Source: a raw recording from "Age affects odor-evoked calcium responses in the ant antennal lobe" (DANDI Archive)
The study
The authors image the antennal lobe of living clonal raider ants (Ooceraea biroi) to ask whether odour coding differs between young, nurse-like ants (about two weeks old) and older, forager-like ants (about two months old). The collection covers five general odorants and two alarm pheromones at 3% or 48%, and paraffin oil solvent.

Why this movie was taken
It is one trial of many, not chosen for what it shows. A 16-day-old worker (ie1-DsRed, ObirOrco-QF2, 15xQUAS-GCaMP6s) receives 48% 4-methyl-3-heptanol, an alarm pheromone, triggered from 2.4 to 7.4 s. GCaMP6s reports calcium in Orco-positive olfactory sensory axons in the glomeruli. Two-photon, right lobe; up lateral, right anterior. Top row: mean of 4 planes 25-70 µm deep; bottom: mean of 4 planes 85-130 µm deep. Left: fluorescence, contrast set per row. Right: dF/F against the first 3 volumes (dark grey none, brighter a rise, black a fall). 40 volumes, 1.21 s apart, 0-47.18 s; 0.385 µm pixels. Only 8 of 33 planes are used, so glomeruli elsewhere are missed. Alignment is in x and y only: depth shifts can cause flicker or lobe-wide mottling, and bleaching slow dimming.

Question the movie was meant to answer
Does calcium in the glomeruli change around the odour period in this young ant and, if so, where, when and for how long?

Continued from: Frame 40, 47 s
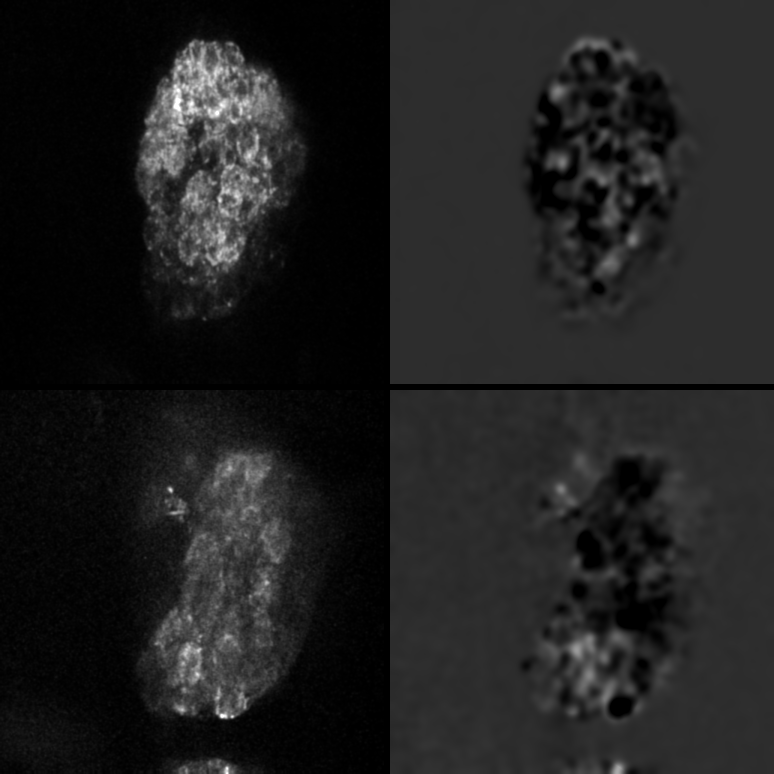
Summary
Olfactory sensory axons carry odour input from the antenna into glomeruli of the antennal lobe, where calcium entry triggers transmitter release; GCaMP6s reports that presynaptic calcium. At 0 s the axons showed their baseline signal. After the trigger at 2.4 s, a small central patch in the deep slab rose faintly by 4 s. A medial-edge glomerulus appeared as a ring at 6 s, was nearly solid by 8 s and held a plateau to about 16 s, well past the trigger's end at 7.4 s. From 8 to 12 s a weaker rise spread across most of the deep slab, averaging about a quarter above baseline outside the strong glomerulus and clearest in its lateral and posterior neighbours. It held to about 22 s, allowing for dimming like the shallow slab's, then faded. The strong glomerulus fell to half by about 29 s, left a rim at 31 s, and had no clear rise at 47 s. Lingering odour, slow receptor shut-off and GCaMP6s decay probably combined to stretch the response. Tissue beyond the medial edge followed a similar course. The shallow slab drifted and dimmed, with only a faint, passing rise at its medial end.

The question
Yes. Calcium rises strongly in one glomerulus at the medial edge of the deep slab: visible by 6 s, strong at 8-16 s, half gone by about 29 s and near baseline at 44-47 s, so it lasts roughly 35-40 s. It also probably rises more weakly and later across much of the deep slab: 27 of 31 blocks about 9 µm wide gained over 10% at 10-18 s, reaching half-height near 10 s and falling to half near 28 s. Drift is an unlikely cause, because deep signals stayed high when the shallow slab briefly returned near its starting texture at 17 s, and because another trial of the same odour in this ant drifted similarly without a broad rise. That other trial repeated only the medial-edge response, so the broad part is not reliable from trial to trial. The movie answers clearly for the strong glomerulus and fairly well for these deep planes; most planes and a solvent trial are missing. One trial cannot address age.

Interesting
1. One early, strong glomerulus is followed about two seconds later by broad, weaker input, peaking after the trigger has ended. Less sensitive receptors responding as odour accumulates could explain this, but why another trial lacked it is unknown; odour delivery, adaptation or a different focal depth are possible. I am fairly sure the broad rise is real and unsure of its cause. Repeated trials with solvent controls, depth correction and odour measured at the antenna would separate these.

2. Tissue beyond the medial edge rises and falls nearly in parallel with the strong glomerulus. It is probably a matching glomerulus in the left lobe, driven by the other antenna; I am moderately sure. In a 3-hexanone trial on this ant the medial edge also responded, within a much broader pattern, so this input may not be specific to the pheromone. Imaging both lobes while covering one antenna, with an odour panel, would test both ideas.

3. The strong glomerulus appears to recover from its core outward, and its core ends below baseline at 47 s. I doubt that this is calcium alone: the core began very bright, dipped at 2 s before odour could act, and faded about as slowly as its surround in the other trial of the same odour. Depth-corrected volumes would show whether rim and core terminals really differ.

